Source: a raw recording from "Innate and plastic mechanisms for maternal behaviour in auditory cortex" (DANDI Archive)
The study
The authors image calcium in excitatory or inhibitory neurons of the auditory cortex of female mice while playing tones, pup distress calls, or calls morphed in tempo. They ask how much of the cortex's sensitivity to pup calls is innate, and how experience with pups and oxytocin shape it.

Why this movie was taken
It is one of many recordings following virgin females co-housed with a mother and litter and tested for pup retrieval every 12 h. Mouse NV25 (C57BL/6) was imaged here 24 h before her first retrieval. The session name lists calls j1a, p26 and j3a; p26 is classed as prototypical (most common interval between syllables), the other two as non-prototypical. Sound times are not stored, so no change can be tied to a particular call. One grey panel: in vivo two-photon imaging of a calcium indicator (not named) in inhibitory neurons; cells brighten as calcium rises with firing. Frames are about 0.26 s apart, 0 to 59.14 s, an excerpt (raw frames 230-463 of 1220). A 3-frame running mean (0.8 s) and slight smoothing blur brief events; contrast is fixed; motion is not corrected. No scale; orientation may be rotated or mirrored. The excerpt was not chosen for its content and may be uneventful.

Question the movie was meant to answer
Do inhibitory neurons change in brightness while pup calls are played, which ones, when, and do they change together or separately?

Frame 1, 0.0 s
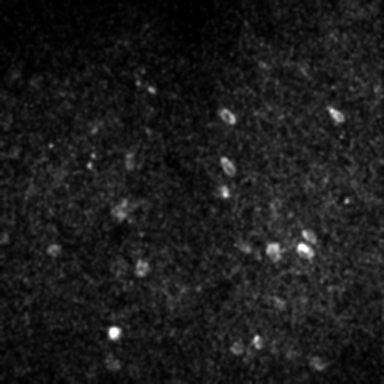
Scattered inhibitory interneurons of the auditory cortex carry the calcium indicator here, about fifteen to twenty cell bodies separated by tissue in which the excitatory majority is unlabelled and unseen. Such sparseness fits GABA-releasing cells, which make up roughly a fifth or less of cortical neurons. When an interneuron fires, calcium enters through voltage-gated channels and the indicator brightens, then fades over a second or so as calcium is pumped out. In other work, sound drives these cells through thalamic and local excitatory input, and their GABA limits and sharpens the timing of excitatory responses. Subtypes such as parvalbumin, somatostatin and VIP cells can respond differently, but nothing here tells them apart. The experiment asks whether pup calls of differing tempo recruit these cells in a virgin a day before her first retrieval, and whether together or singly.

Several neurons, including two oval ones in the upper middle, show a bright rim around a dim centre, as expected of indicator kept out of the nucleus. Two cells are far brighter than the rest: a compact round one, filled throughout, and the lower cell of a touching pair. Either may be very active, or overloaded with indicator and unhealthy. The fine dots are probably processes. A single frame cannot separate firing from indicator level, so this serves as the baseline.

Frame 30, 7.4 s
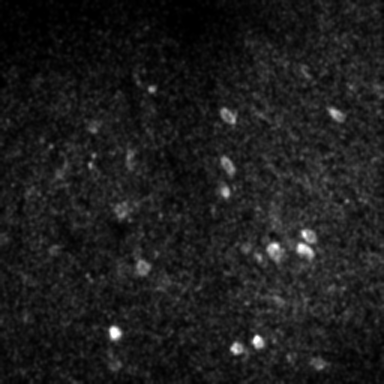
Interneurons fire on their own schedules here, but several also brighten together once, near 3.3 s. The touching pair, the larger cell to their left, the upper peripheral cell and the upper oval gain between about a third and double from their lows near 2 s, and the diffuse signal of fine processes rises by about a quarter. Shared input is a likely cause.

The compact round cell is plainly active. Its calcium falls by nearly half by 1.5 s, recovers by 2.8 s, falls again by 4.6 s and is high again at 7.4 s. Such swings favour repeated firing over a cell simply overloaded with indicator.

Two neighbours near the lower edge differ. The right-hand cell dims by 1.5 s, brightens strongly by 2.6 s, drops to about half near 4.4 s and climbs again to a broad peak from 5.6 to 6.7 s. Calcium normally clears within a second or two, so this probably reflects repeated bursts. Its left neighbour stays dim until about 6.5 s, then more than doubles by 7.2 s. Tissue movement is an unlikely cause, because it should have changed both together.

Activity is therefore mostly separate with one shared rise. Whether calls or spontaneous activity drove either cannot be told.

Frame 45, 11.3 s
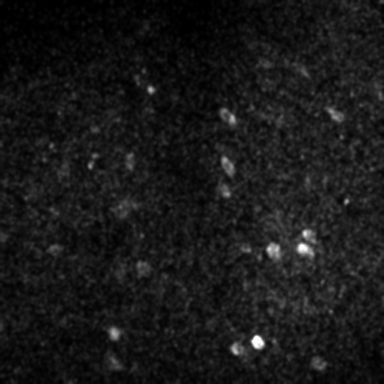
The right-hand cell of the lower pair starts a new bout of firing while several other interneurons quiet down. Its calcium signal sags to a low near 10.0 s, then climbs by 10.8 s and peaks at 11.3 s, probably from a fresh burst of spikes. Its left neighbour, which had just joined in, stays raised until about 9 s and then fades, so the two again run on separate schedules.

The compact round cell peaks near 7.7 s, then loses almost half of its brightness between 9.2 and 11.3 s, as expected when calcium raised by sustained firing is cleared.

The ring-shaped cell above it and the cell beneath the lower oval also dim by 10.8 s. That shared decline could reflect less common drive, but a slight focus shift could contribute. Such a shift explains the right-hand cell's opposite rise less easily. Two faint bodies beside the larger cell left of the touching pair brighten weakly around 8.2 to 8.7 s, possibly brief firing.

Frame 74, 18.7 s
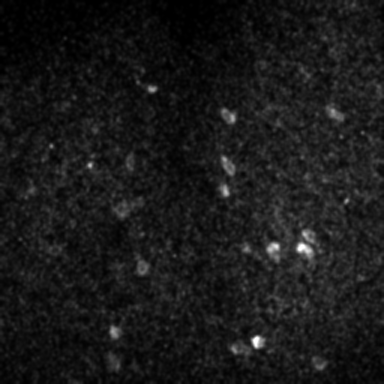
The right-hand cell of the lower pair ends its bout and fires again at least twice. Its calcium falls from the 11.3 s peak to a low by 13.8 s, recovers at 14.8 s, sinks to about half of that by 17.9 s and jumps back by 18.4 to 18.7 s, as expected if short bursts alternate with clearance.

A faint interneuron on the far side, left of the ring-shaped cell, probably fires briefly in between. Its signal roughly triples by 15.4 s, revealing a complete ring of cytoplasm, and is back near baseline by 16.4 s. Its quiet neighbours make a general brightening an unlikely cause, though a small focus change cannot be excluded.

The compact round cell dims about fourfold from its 7.7 s peak by 13.8 s, then brightens in steps to a peak near 17.2 s before fading. The left cell of the lower pair rises and falls with it, more weakly, while its immediate neighbour does not share the later peak. The round and left cells may therefore share some input, though one overlap is weak evidence.

All three are dim at 13.8 s and brighter at 14.8 s, so a brief common drive is possible. The lower touching cell gains modestly near 17 s; the ovals hold fairly steady.

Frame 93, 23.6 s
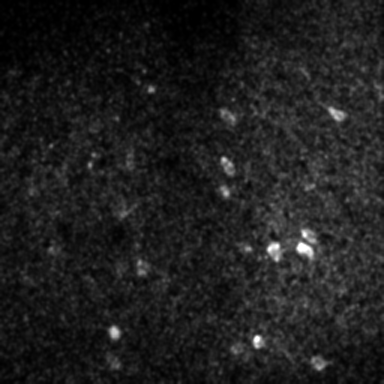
Several interneurons brighten together at 23.6 s, more strongly than in the shared rise near 3.3 s, although a brief shift in focal depth may contribute. Both cells of the touching pair, the larger cell to their left, the compact round cell and the right-hand cell of the lower pair all rise from lows at 22.5 to 23.0 s, as a shared volley of input could produce. The diffuse signal of fine processes climbs by about 40% on that side at the same time. However, the two most peripheral cells also brighten and reveal tapering processes, the upper oval and the ring-shaped cell sag to a low near 23.0 s, and a broad cell body on the far side gives way to a thin streak. Calcium entry does not redraw outlines like this; a slightly different optical plane does. Movement by the mouse could both shift the tissue and, through arousal, drive interneurons, so firing is not excluded.

Before this, the right-hand cell of the lower pair ended its bout, falling from 18.7 s to a low by 20.2 s and recovering only weakly near 21 s. The compact round cell brightened modestly near 21.5 to 22.0 s and faded by 23.0 s, so its rise at 23.6 s is a separate one that belongs with the group.

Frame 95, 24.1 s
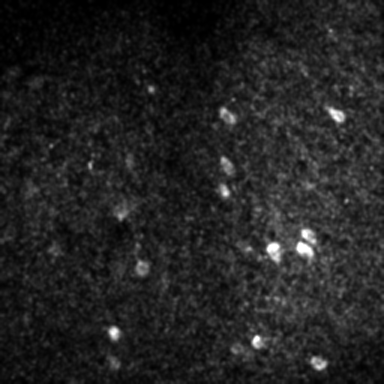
Several interneurons are probably firing together after all: their calcium signals stay high or climb while the tissue appears to settle back toward its earlier plane. By 24.1 s the ring-shaped cell is round again, the streak on the far side has broadened back into a cell body, and the peripheral cells' tapering processes are less visible. If focus alone had caused the brightening at 23.6 s, it should now be reversing. Instead, the upper cell of the touching pair brightens further, its partner and the larger cell to their left stay very bright, and both peripheral cells gain. This strengthens the case for shared drive, perhaps from sound or from arousal linked to the movement, though the plane may not be fully restored.

Not every cell joins. The lower oval dims slightly as the cell beneath it brightens, and the right-hand cell of the lower pair merely holds. The upper oval's recovery could be focus alone.

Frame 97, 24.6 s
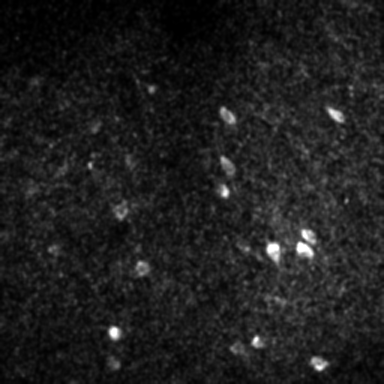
The shared volley is probably ending, with calcium still high in the most strongly driven cell bodies. The touching pair and the larger cell to their left stay very bright through 24.6 s, although the brightest of these are near the display ceiling and could hide further change. The diffuse glow around them fades, as expected if it came partly from calcium in fine dendrites and axons, which generally clear calcium faster than cell bodies. The right-hand cell of the lower pair and the upper peripheral cell also dim slightly.

The far-side cell, blurred at 24.1 s, regains its rim and dim centre, so the tissue is probably nearer its earlier plane. The core group's persistent brightness therefore favours real firing over focus. The upper peripheral cell's outline narrows, however, so some movement may remain and its dimming is ambiguous.

The compact round cell brightens slightly as these others fade, again suggesting partly separate drive.

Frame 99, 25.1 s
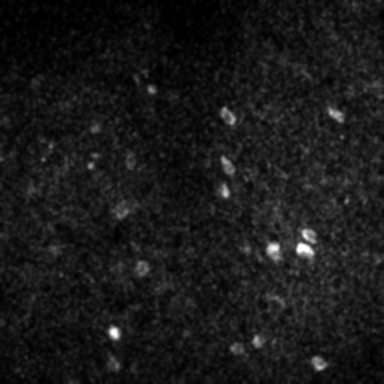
The shared volley is now subsiding, as most of the recruited interneurons stop firing or slow down and clear their calcium. The upper cell of the touching pair, the larger cell to their left, both peripheral cells, the right-hand cell of the lower pair and the cell beneath the lower oval all dim by 25.1 s. The upper touching cell and the lower peripheral cell show their dim nuclei again as the surrounding glare drops.

The decline is uneven. The lower touching cell stays very bright, so it probably received stronger drive, fired longer or clears calcium more slowly, though the display ceiling may hide some fading. The compact round cell dims only slightly. The upper oval fades by about a fifth while the lower oval barely changes, which argues against a uniform loss of signal.

Some movement persists: the larger cell loses its tapering lower end and the far-side cell blurs again. Part of the dimming may therefore be focus, and the cause of the volley remains unknown.

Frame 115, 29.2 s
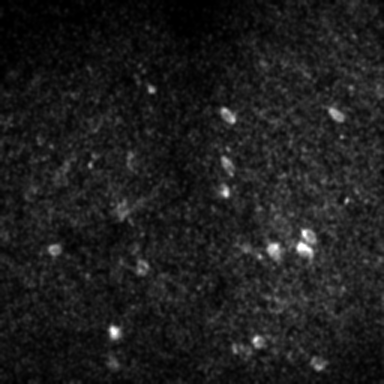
A faint interneuron on the far side, left of the ring-shaped cell, probably fires again at the end of this interval, as it did near 15.4 s. Its cell body is barely detectable through 28.4 s, then stands out with a bright rim by 29.2 s, fast enough for calcium entry during a burst. However, another far-side cell's outline changes and a thin process appears beside it, while the left cell of the lower pair breaks into patches, so a slight plane shift may have helped to reveal it.

Before this, the earlier volley decays unevenly. The lower touching cell clears too: it falls by about a quarter by 26.1 s, so its brightness during the volley was a real transient on a high resting level. The upper touching cell and the larger cell dim by 25.6 s, rebound near 26.6 s and dim again by 28.2 s. The compact round cell loses half its signal by 26.1 s, recovers by 27.1 s, sags, and rises again by 28.7 s. The cell beneath the lower oval recovers from 27.9 s.

Gains near 29.2 s in the upper touching cell, the larger cell, the upper oval and the right-hand cell of the lower pair, with a faint rise in diffuse signal, suggest weak shared drive or focus.

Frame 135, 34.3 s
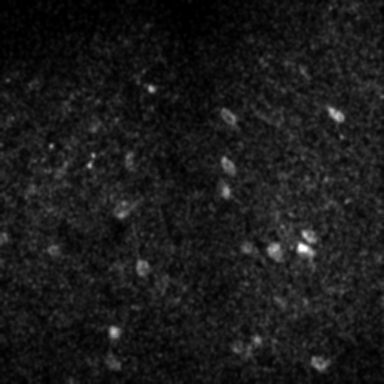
A smaller group of interneurons probably fires around 31.5 to 31.7 s, while others fall quiet. The compact round cell, the larger cell left of the touching pair, both touching cells and both peripheral cells brighten together from lows near 31.0 s, and the diffuse signal of fine processes rises by about a quarter on their side. The lower touching cell, which had settled after the earlier volley, climbs by about a quarter, holds until 33.0 s and is back down by 34.3 s, so it fires with the group rather than being constantly bright.

The cells then diverge. The larger and upper touching cells fade by 32.5 s, but the upper peripheral cell stays high to 33.8 s and the compact round cell to 33.3 s before dimming. Uneven durations suit a shared drive followed by different firing. The cell beneath the lower oval changes shape at 31.0 s, so movement may contribute to the dip and rebound.

The right-hand cell of the lower pair and the cell beneath the lower oval instead decline, with only partial recoveries later, which movement or a general brightening would not explain.

The rimmed cell that brightened at 29.2 s peaks by 29.7 s and fades by 31.0 s, consistent with clearance after a burst.

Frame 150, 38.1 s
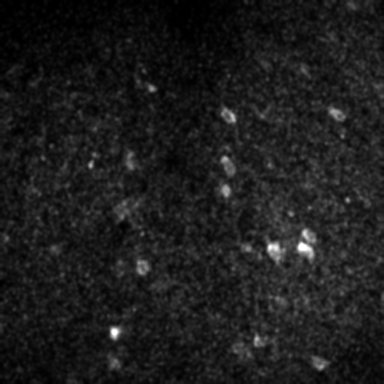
The compact round cell probably begins another bout of firing, joined late by the larger cell left of the touching pair. The round cell's calcium sags to a low at 35.6 s, is higher by 36.6 s, dips slightly and is still climbing at 38.1 s, about twice its low. This stepwise climb suits repeated spikes outpacing clearance. The larger cell instead dips at 37.4 s and brightens sharply by 38.1 s, so the two may share a late input but not the whole rise. The lower touching cell and the diffuse signal also edge up at the very end.

Other interneurons do not follow. The upper peripheral cell fades to a low by about 35.3 s and stays low until 37.1 s, as expected when calcium clears after its earlier peak. The upper touching cell drops by 35.3 s and only partly recovers, while its partner holds steady.

The far-side cell blurs and the larger cell regains a tapering lower end, so a focus shift may add to the larger cell's gain. It explains the round cell's gradual rise less well.

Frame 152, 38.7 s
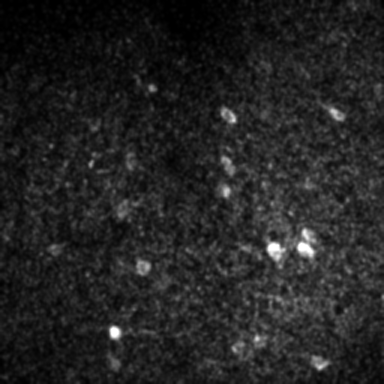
A second broad volley is probably starting, with calcium rising in many interneurons and in the fine processes around them. The larger cell left of the touching pair, the lower touching cell and the compact round cell climb through 38.4 s and are very bright by 38.7 s, so the late input I suspected is probably shared more widely. The ring-shaped cell, both peripheral cells and the left cell of the lower pair also gain between about a quarter and a half. The diffuse signal around this group strengthens by about 40% within the half second, as expected if spikes and synaptic input load dendrites and axons with calcium. Against it, a dark round gap stands out above the larger cell, probably an unlabelled cell body or a small vessel.

Recruitment is uneven: the upper oval gains modestly, while the upper touching cell, the lower oval and the right-hand cell of the lower pair change little.

As at 23.6 s, the upper peripheral cell reveals a tapering process, and a thin process appears beside the round cell. Calcium entry could light these up, but a plane shift may contribute, so movement-linked arousal or sound remain possible drivers.

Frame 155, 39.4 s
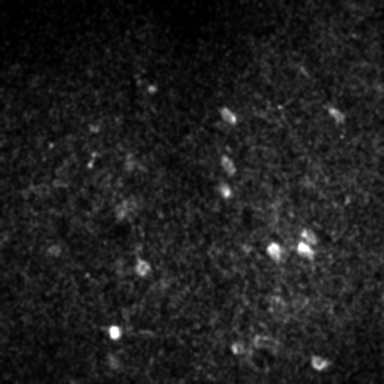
The second volley is probably subsiding in the fine processes first, while calcium stays high in the most strongly driven cell bodies. The diffuse signal around the touching pair and the larger cell is still strong at 38.9 s, then fades by 39.4 s, repeating the order seen after the first volley. The larger cell dims at its edges and loses its side bulge, whereas the lower touching cell and the compact round cell stay very bright, near the display ceiling.

The optical plane is also shifting, so not all of this fading is calcium clearance. From 39.2 s the right-hand cell of the lower pair opens from a compact spot into a thin arc beside a dark gap, so its firing cannot be judged here. The upper peripheral cell loses its tapering process as it dims, and the lower one shows its nucleus clearly. The ring-shaped cell and the cell beneath the lower oval brighten modestly, from late firing or focus.

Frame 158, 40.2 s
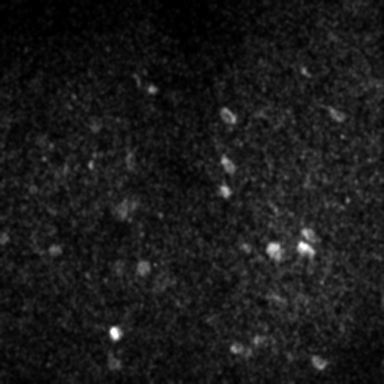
The second volley winds down across nearly all of the recruited interneurons. By 40.2 s the larger cell left of the touching pair has lost about a fifth of its signal, the compact round cell and the lower touching cell nearly as much, and the lower peripheral cell more than a third, while the diffuse signal from fine processes weakens further. The compact round cell still stands out, because it peaked later than the larger cell, so it probably fired slightly longer.

The ring-shaped cell and the cell beneath the lower oval lose the modest gain they had made by 39.4 s. The ring-shaped cell also loses its rim and dim centre after 39.7 s, which points to a change of optical plane as well as any clearance. The right-hand cell of the lower pair likewise shrinks from an arc to a faint patch, and the upper peripheral cell dims as a thin process reappears beside it. The tissue is therefore probably still moving slightly, and in these cells fading alone cannot show that firing stopped.

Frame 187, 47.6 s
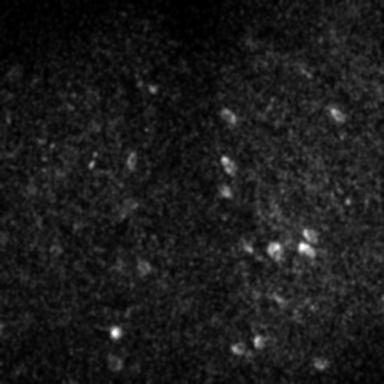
The right-hand cell of the lower pair fires several bursts in succession, and a further shared rise in other interneurons follows. The right-hand cell brightens strongly by 41.5 s, dips near 42.0 and 43.5 s, peaks near 44.5 s and fades by 47.6 s. Its return from a faint patch may include refocusing, but its body remains clear through the peaks and the final dimming, which favours calcium entry and clearance. Its left neighbour stays low throughout.

The compact round cell clears meanwhile, reaching a low near 43.5 s and again at 45.1 s. Around 46.3 s it more than doubles, the larger cell and the upper touching cell gain by about 40% or more, the ring-shaped and lower touching cells rise too, and the diffuse signal climbs by about a sixth. All fade by 47.6 s, so this is probably a weaker volley of shared input. The right-hand cell of the lower pair declines through it, so it does not take part, and the upper peripheral cell gains only a little.

Blurred far-side bodies fade by 47.6 s while an elongated cell above them gains a rim, so the plane has probably shifted again there.

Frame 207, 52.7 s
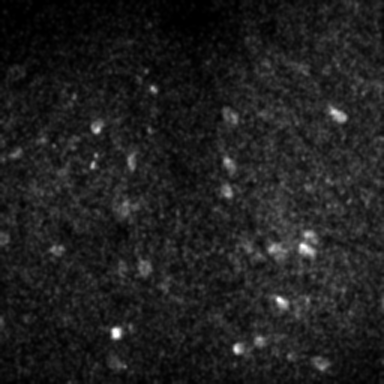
A previously faint interneuron below the touching pair probably begins firing as the tissue also drifts in depth. Its body emerges as a thin streak by 49.4 s and a fuller shape by 50.9 s, then brightens strongly by 52.7 s. The change in outline suggests refocusing at first, but the later gain within a settled shape better fits calcium building up over repeated spikes. On the far side, a cell above the two bright dots likewise appears from 49.4 s and is strong by 51.2 s, while the upper oval, larger cell and lower oval lose definition. The field also slides sideways slightly and its fine structure changes, so drift remains a strong alternative. The touching pair's dips near 48.4 and 50.4 s probably belong to this movement.

The compact round cell's calcium falls to a low near 51 s, then more than doubles by 52.7 s and is still rising. The left cell of the lower pair brightens from about 52.0 s, while its right-hand neighbour, which faded by 49 s, stays low. This repeats the pairing seen near 17.2 s, so shared input to the round and left cells is now more likely. The upper peripheral cell brightens briefly near 49.7 s and again by 52.7 s.

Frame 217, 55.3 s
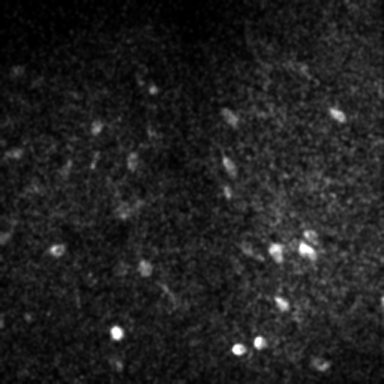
A broad rise near 53.3 s is followed by a bout in both cells of the lower pair. At 53.0 to 53.5 s the cell below the touching pair, the cell beneath the lower oval, the ring-shaped, rimmed and broad cells on the far side, and the upper oval all brighten, and the diffuse signal on the far side rises by about a third. Shared input is likely, but the touching pair and the larger cell do not join and dim by 54.0 to 54.5 s, so a plane shift probably favours some cells over others.

The left cell of the lower pair climbs steadily through this, reaching a high level by 54.3 s. Its right-hand neighbour follows about a second later, rising steeply from 53.5 s to a peak near 54.8 s, while the compact round cell stays very bright. These three overlap, so they may share some input but differ in when they reach threshold.

The cell below the touching pair fades by 54.8 s while keeping its outline, which supports a real burst followed by clearance. The cell beneath the lower oval narrows as it fades, so focus may contribute. The rimmed far-side cell keeps brightening to about 55.0 s, and the larger and touching cells recover by 55.3 s as the upper touching cell regains its rim, probably with another plane shift.

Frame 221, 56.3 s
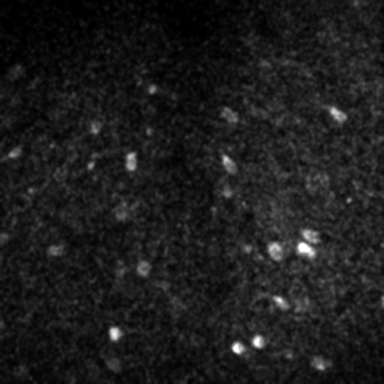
The overlapping bout in the lower interneurons is probably winding down while the optical plane shifts again. A brief shared rise comes first: near 55.6 s the larger cell left of the touching pair, both peripheral cells and the diffuse signal peak together, then fade by 56.3 s. The larger cell then shows a rim and dim nucleus, so clearance after a short burst and refocusing through the cell's middle could both contribute. The compact round cell and the left cell of the lower pair hold until about 55.8 s and then dim together by 56.3 s, the round cell by nearly a third and the left cell by about a fifth, again consistent with some shared input. The right-hand cell changes shape but stays bright, and the lower touching cell remains very bright.

Other changes look more optical. The cell below the touching pair narrows as a thin curved process appears beside it, and the rimmed far-side cell left of the ring-shaped one loses its ring. Meanwhile the upper touching cell broadens, and an elongated far-side cell sharpens and brightens by 56.3 s. Firing in that elongated cell is possible but unproven.

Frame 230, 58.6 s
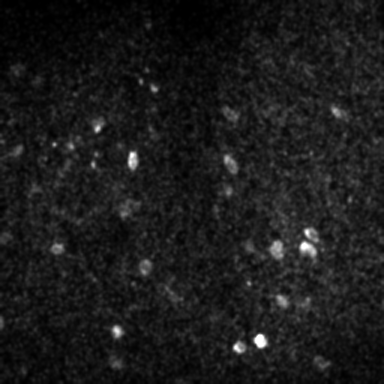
The right-hand cell of the lower pair probably ends one bout and starts another. Its calcium falls by 56.8 s and stays low through 57.3 s, then climbs from 57.6 s to fill the whole body brightly by 58.4 to 58.6 s. Its left neighbour does the reverse, staying bright through the dip and fading as the right-hand cell peaks. A common loss of focus cannot easily explain opposite changes in adjacent cells, so separate firing is likelier.

The compact round cell clears by almost half to a low near 57.9 s and recovers only partly by 58.6 s, while the left cell holds until about 58.1 s, well after the round cell's fall. Any input these two share therefore does not fix how long each fires. Both peripheral cells also fade, consistent with clearance, and the cell below the touching pair dims slightly.

The elongated far-side cell brightens by a fifth within the first 0.3 s and more slowly to 58.4 s, possibly from firing. But the field slides sideways at that first step, the cell narrows as nearby dots emerge, and the rimmed far-side cell regains its ring, so plane shift may contribute. The lower touching cell stays very bright, now crescent-shaped.

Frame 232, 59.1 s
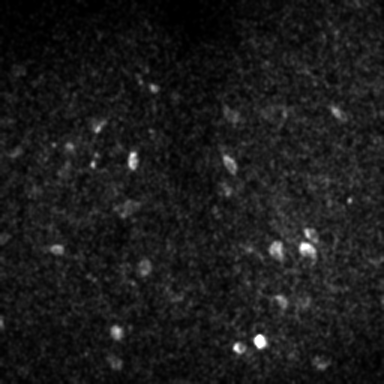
The right-hand cell of the lower pair is still in its latest bout as the excerpt ends, filled and very bright throughout, though the display ceiling may hide change. Its left neighbour stays dimmer with a dark centre, so the two again differ. No new volley appears.

The other changes look mostly like tissue movement. By 59.1 s the larger cell gains a tapering lower end, the cell below the touching pair thins to an arc as it dims, the rimmed far-side cell flattens, and the upper touching cell loses part of its rim. The upper oval and ring-shaped cell also fade slightly, so calcium clearance and focus cannot be separated there.

Across the excerpt, inhibitory neurons fire both separately, most convincingly in the right-hand cell of the lower pair, and together. Two broad volleys near 24 and 39 s stand out above weaker shared rises near 3.3, 31.5, 46.3, 53.3 and 55.6 s. Those at 24.1, 31.5, 38.9, 46.3 and 53.2 s are evenly spaced, about 7 s apart. Repeated sounds could produce such a rhythm, but so could a spontaneous or arousal rhythm, and without sound times neither pattern can be attributed to pup calls.

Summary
Inhibitory interneurons restrain and time the excitatory cells of auditory cortex. When they spike, calcium enters and the indicator brightens, then fades as calcium is cleared. Here the labelled cells mixed separate firing with shared rises. In the lower pair, the right-hand cell rose at 2.6, 5.6 and 11.3 s, fired repeatedly from 41 to 46 s with a peak near 44.5 s, and rose again near 54.8 and 58.6 s. Its left neighbour was active near 7 to 9, 17 and 53 to 58 s. The compact round cell waxed and waned about fourfold, peaking near 7.7, 17.2, 24.6, 32.5, 39.3, 46.6 and 54 to 56 s, so it was not simply overloaded with indicator. Most cells joined broad volleys at 23.6 to 25.1 s and 38.1 to 40.2 s, when the diffuse signal of fine processes rose by over half near the touching pair and by about a quarter on the far side. Weaker shared rises came near 3.3, 31.5, 46.3, 53.3 and 55.6 s. Outlines changed at times, and the tissue drifted after 47 s, so some brightening is refocusing, above all in the last 12 s.

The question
The movie answers this partly. Inhibitory neurons do change in brightness, both separately and together. The right-hand cell of the lower pair is the best case for separate firing: it is dim at 38.1 s and very bright at 59.1 s, its course shows no overall relation to the diffuse signal, and it opposes its neighbour at 57.6 to 58.6 s. Yet the pair is not strictly opposed, since both were high at 7 to 9 and 54 to 56 s. Shared changes are clearest at 24.1 and 38.9 s. Brief plane shifts may add to both, but the sideways movement then was tiny, and a small depth change does not readily explain brightening of the diffuse signal across the labelled tissue. The lower oval changed little. Whether calls drove any of this cannot be told, because sound times are missing.

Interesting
1. Shared rises at 24.1, 31.5, 38.9, 46.3 and 53.2 s are 6.9 to 7.4 s apart. Shuffled versions of the diffuse signal rarely repeat so regularly at any interval from 5 to 13 s (about 4%). Another mouse hearing prototypical calls showed a spacing near 10 s, while the other two recordings from this mouse showed no clear 7.4 s rhythm. Regularly repeated sounds or a slow internal rhythm could explain this. Confidence is low; the stored stimulus log or the full recording would decide. Arousal alone is a less obvious cause, since in other work it moved individual auditory cortex neurons up or down (PMC10216262), but pupil and running records would test it.

2. The left cell of the lower pair and the distant round cell brightened together near 7 to 9, 17 and 53 to 56 s, and matched better than time-shifted traces usually did (correlation 0.38, against 0.19 for the top 5% of shifts). They may share a subtype or input. Confidence is low to moderate, because the round cell also joined rises that the left cell did not. The full recording, corrected for motion, would check this.

3. The elongated far-side cell was faint at 0 s, rimmed at 47.6 s and very bright by 58.4 s, while the upper oval faded. Its signal doubled within a second at about 56.5 s, as firing could do, but the field slid sideways at that moment, so a depth change is at least as likely. Volumetric imaging or a calcium-insensitive second fluorophore would show whether its calcium truly rose, and later labelling for parvalbumin, somatostatin or VIP could identify it.

